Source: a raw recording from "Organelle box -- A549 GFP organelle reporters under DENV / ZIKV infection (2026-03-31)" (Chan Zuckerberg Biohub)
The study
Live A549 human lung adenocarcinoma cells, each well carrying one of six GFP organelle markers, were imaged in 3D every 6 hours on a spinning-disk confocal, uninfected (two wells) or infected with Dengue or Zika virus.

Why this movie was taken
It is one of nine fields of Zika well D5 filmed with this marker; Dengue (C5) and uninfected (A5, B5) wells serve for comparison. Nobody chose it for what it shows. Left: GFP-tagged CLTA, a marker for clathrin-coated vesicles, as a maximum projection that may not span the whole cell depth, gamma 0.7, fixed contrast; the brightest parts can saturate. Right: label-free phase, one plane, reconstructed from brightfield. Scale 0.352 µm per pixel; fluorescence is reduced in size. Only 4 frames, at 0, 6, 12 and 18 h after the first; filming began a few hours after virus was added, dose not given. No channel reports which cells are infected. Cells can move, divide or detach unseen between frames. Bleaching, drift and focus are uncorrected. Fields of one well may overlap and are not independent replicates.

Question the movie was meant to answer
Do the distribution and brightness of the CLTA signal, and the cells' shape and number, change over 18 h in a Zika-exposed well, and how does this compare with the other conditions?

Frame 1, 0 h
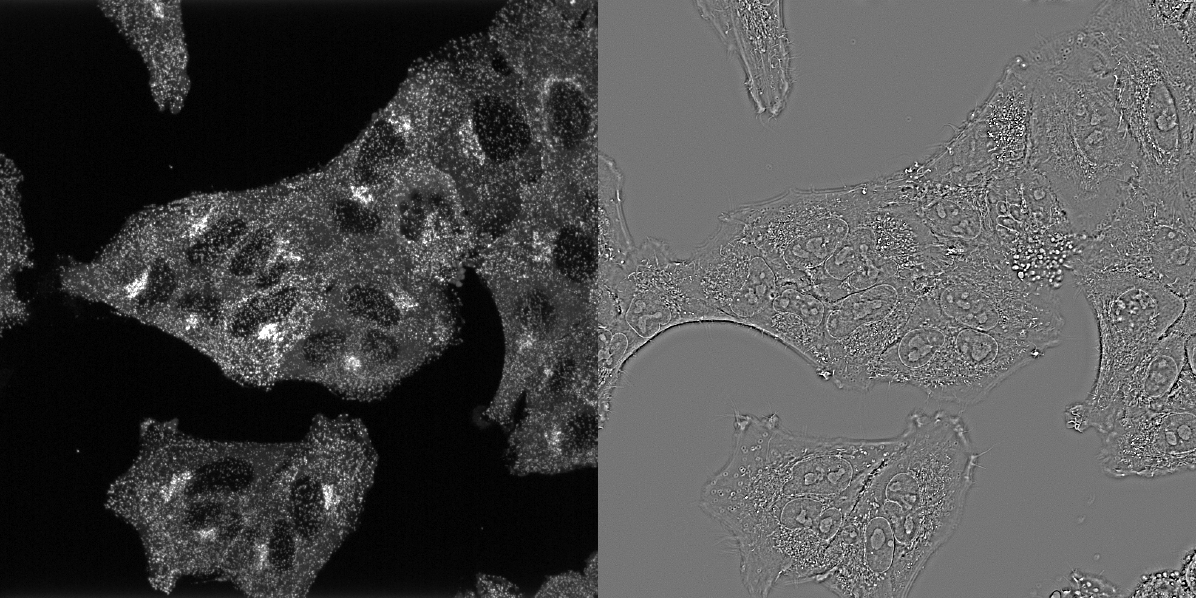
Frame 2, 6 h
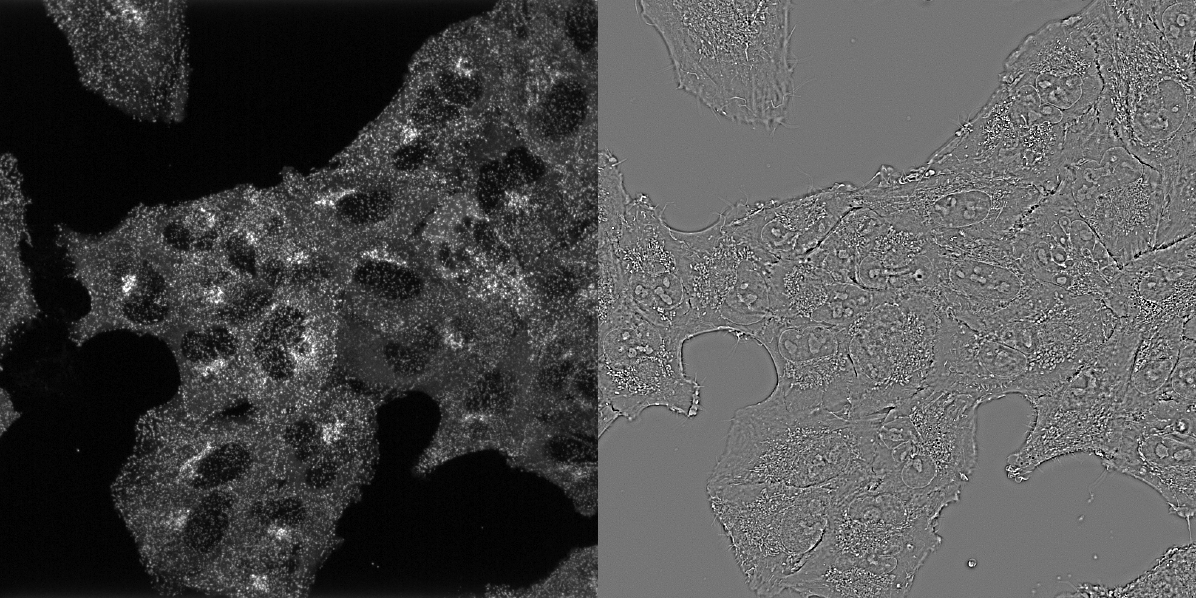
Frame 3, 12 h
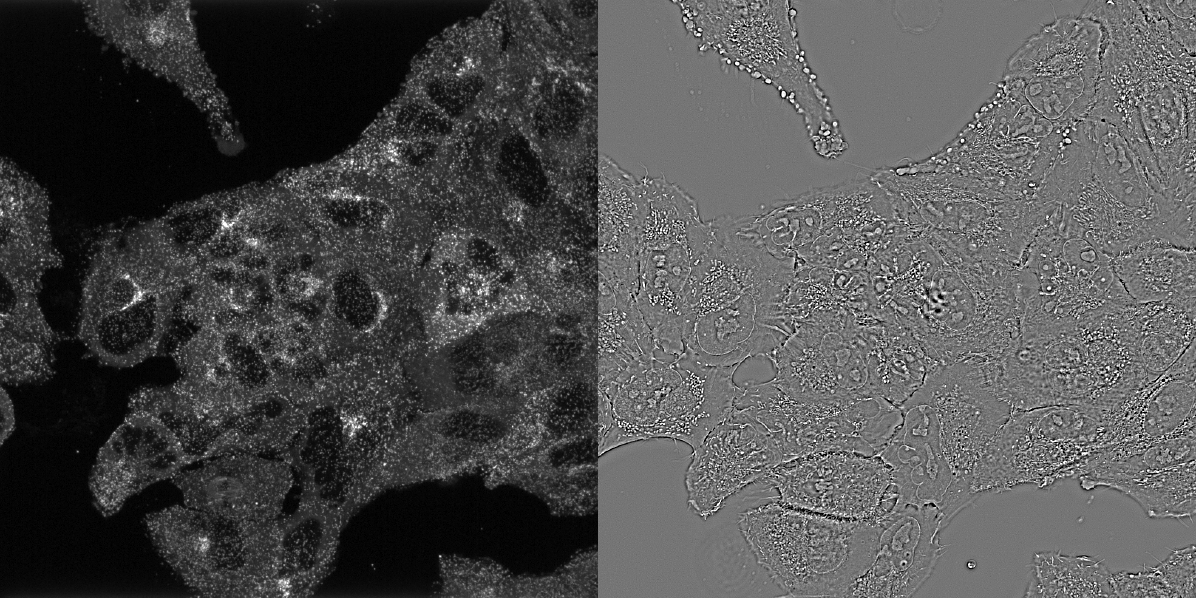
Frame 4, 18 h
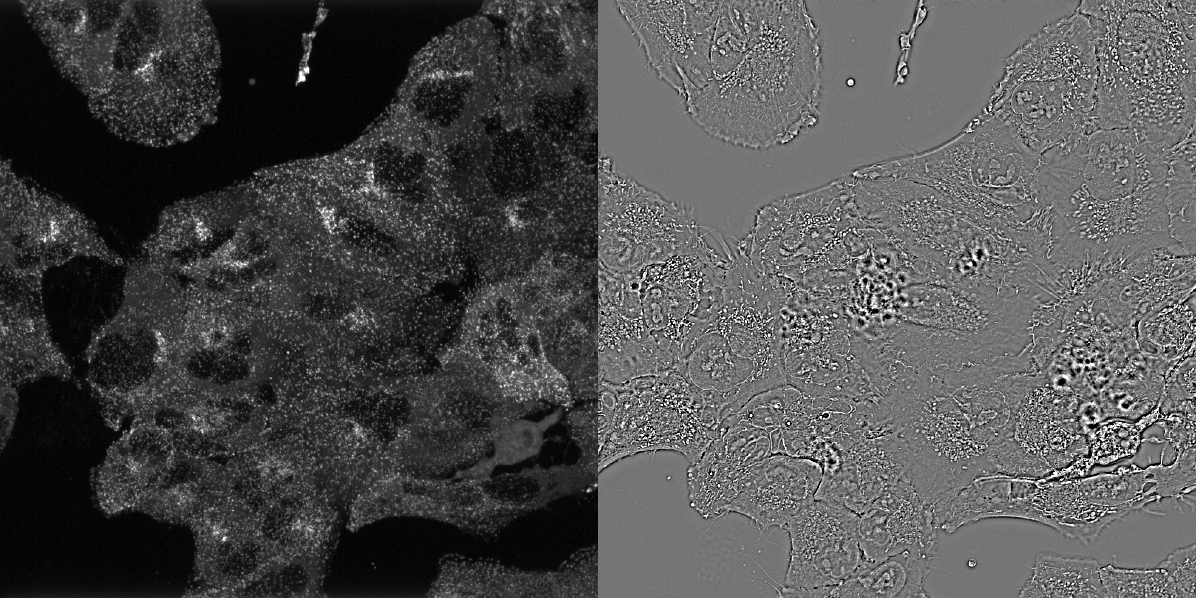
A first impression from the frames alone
Coarse bodies, dark in phase, appear late and in clusters in some cells, without matching holes in the CLTA projection. Frames: bodies of this kind are obvious in one small group at 12 h and in several cells at 18 h, while many neighbours stay clear. Earlier comparison in the notes: a second of three Zika fields gains them, and the two uninfected fields and one Dengue field examined show almost none at 18 h. Known: Zika can drive ER-derived vacuolation. Inference: the patchy, late onset would suit cells reaching a late infection stage at different times. Swollen endolysosomes, engulfed debris or material lying above the cells remain open. The absence of CLTA holes means the bodies may be covered by coats above or below, lie outside the projection, or not be voids.

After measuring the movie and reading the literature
Dark phase clusters: filled blebs likelier than vacuoles
Coarse dark-and-bright dots gather by 18 hours in two of three Zika fields; in one field they match protein-filled bulges rather than empty holes, while in the field reported here neither holes nor filled bulges could be matched, so their identity and any link to infection stay unproven.

First, what could not be tested: whether the bodies lie above or inside the sheet, whether the cells are infected, and whether they are dying. And one test went against me: in the main movie none of five groups shows GFP-filled dark bodies.

The observation holds. Coarse dark blobs number 11, 2, 13 and 103 at 0, 6, 12 and 18 h, in the groups named. Two corrections: the groups contain as many bright spots as dark, and a cluster of bright, GFP-filled bodies already exists at 0 h.

Clusters are clear in two of three Zika fields and in none of one Dengue and two uninfected fields at 18 h. The automatic count is less clean: ZIKV_4 and DENV_7 each have one small group, and uninfected fields have groups at earlier times. With one Zika well and four movies unopened, this is a suggestive association only.

What are they? The firmest evidence comes from ZIKV_8, where both 18 h groups tested contain GFP-filled bodies. In one, the dark bodies hold 13% more GFP than their surroundings (n = 39); in the other it is the bright bodies, by 12% (n = 55), with the dark spots 9.5% lower (n = 54). No displaced position matched either gain. Cytosol-filled bodies are not vacuoles. Opposite polarities for filled bodies fit blebs at different heights, though that step is inferred and the dark spots of the second group are probably gaps. Among smooth lobes chosen by rule, polarity is mixed (4 of 7 dark in one group, 1 of 11 in the other); my earlier hand-picked examples omitted a contrary one and are withdrawn.

In the main movie the question remains open. A dimming of 10-20% at the dark bodies would have been detected in each group and was not, so deep holes are excluded; shallow vacuoles, endolysosomes or faint overlying blebs are not. Only one of five groups adjoins a retracted cell. I put blebs at about 80% in ZIKV_8 and 45% here.

The projection and single phase plane matter: height may create the dark contrast, and maximum projection can mask shallow holes.

Nearest paper opened: PMC7349056, where Zika-infected A549 cells without RIG-I bleb and die, wild-type largely not. Zika vacuoles are reviewed in PMC6971992. No paper on this dataset was found. What might be new is a late, clustered appearance in Zika-exposed reporter cells, not shown to be due to infection. Verdict: observation confirmed, late-infection vacuoles not supported, cause untested; the z-stack would decide.

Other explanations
ER-derived vacuoles of late Zika infection: about 5% in ZIKV_8, 20% in main. For: late, patchy, 2 of 3 Zika fields. Against: GFP-filled bodies in both ZIKV_8 groups; no holes of 10-20% or more in any of 5 main groups. Shallow vacuoles under or over cytoplasm remain possible.
Swollen endolysosomes, macropinosomes or engulfed debris: about 10% in ZIKV_8, 25% in main. For: small bodies need not leave CLTA holes. No endolysosomal marker here.
Focus or reconstruction effect without distinct bodies: about 5% and 10%. For: equal dark and bright spots and no GFP match in main. Against: local groups amid sharp neighbours. Focus may set the polarity.
Ordinary turnover, crowding or well difference rather than virus: cannot be separated with one Zika well. Uninfected1_5 is the most crowded at 18 h (cell fraction 0.88) with 3 blobs, against crowding alone.

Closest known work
PMC7349056 (opened at search terms), nearest: Zika-infected A549 cells lacking RIG-I shrink and bleb (its Fig. 3E, by text) and undergo apoptosis; wild-type A549 show little of this over 6 days at low dose. Same: cells, virus, blebbing. Differs: knockout, days, no CLTA or 3D phase. Left as new: at most clustered blebs within about a day in Zika-exposed reporter cells, unlinked to infection.
PMC6971992 (review, opened at search terms): summarises Monel et al. 2017, ER-derived vacuoles and paraptosis-like death. Differs: voids, not shown here.
PMC6249643 (opened at search terms): label-free tomography of rounding and blebbing with vaccinia, herpes and rhinovirus. Differs: virus and cell.
PMC7697661 (abstract only): vacuoles and apoptosis in Zika-infected neural progenitors.

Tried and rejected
LoG sigma 2.5: counts granules everywhere. Group GFP versus ring: mixed signs (main central 0.109 vs 0.098, right 0.146 vs 0.126, upper equal, low 0.083 vs 0.107), dominated by neighbouring cells. Displaced-panel correlation: finds in-focus blebs (0.31-0.37), null in the main dark groups, mostly null in the ZIKV_8 middle group. First-draft hand-picked lobes: withdrawn as evidence; I cited dark ones (-23, -53, -69) and left out a fourth, phase +17, from the same a check, and placing all three dark lobes over the dim cell was not checked. Replaced by the all-body test of a check. Also corrected: in DENV_7 the 12 h group lies at a gap between retracted cells, not clearly on a rounded cell. Panel offset within about 3 px in the main movie; it could weaken a body-scale match.
Could the data processing produce it? One phase plane of a reconstructed volume can turn height into polarity, so 'dark' may be optical; the maximum GFP projection can mask shallow holes and hide faint blebs above bright cytoplasm; 6 h gaps hide how groups form. Gamma was undone before GFP ratios were computed.

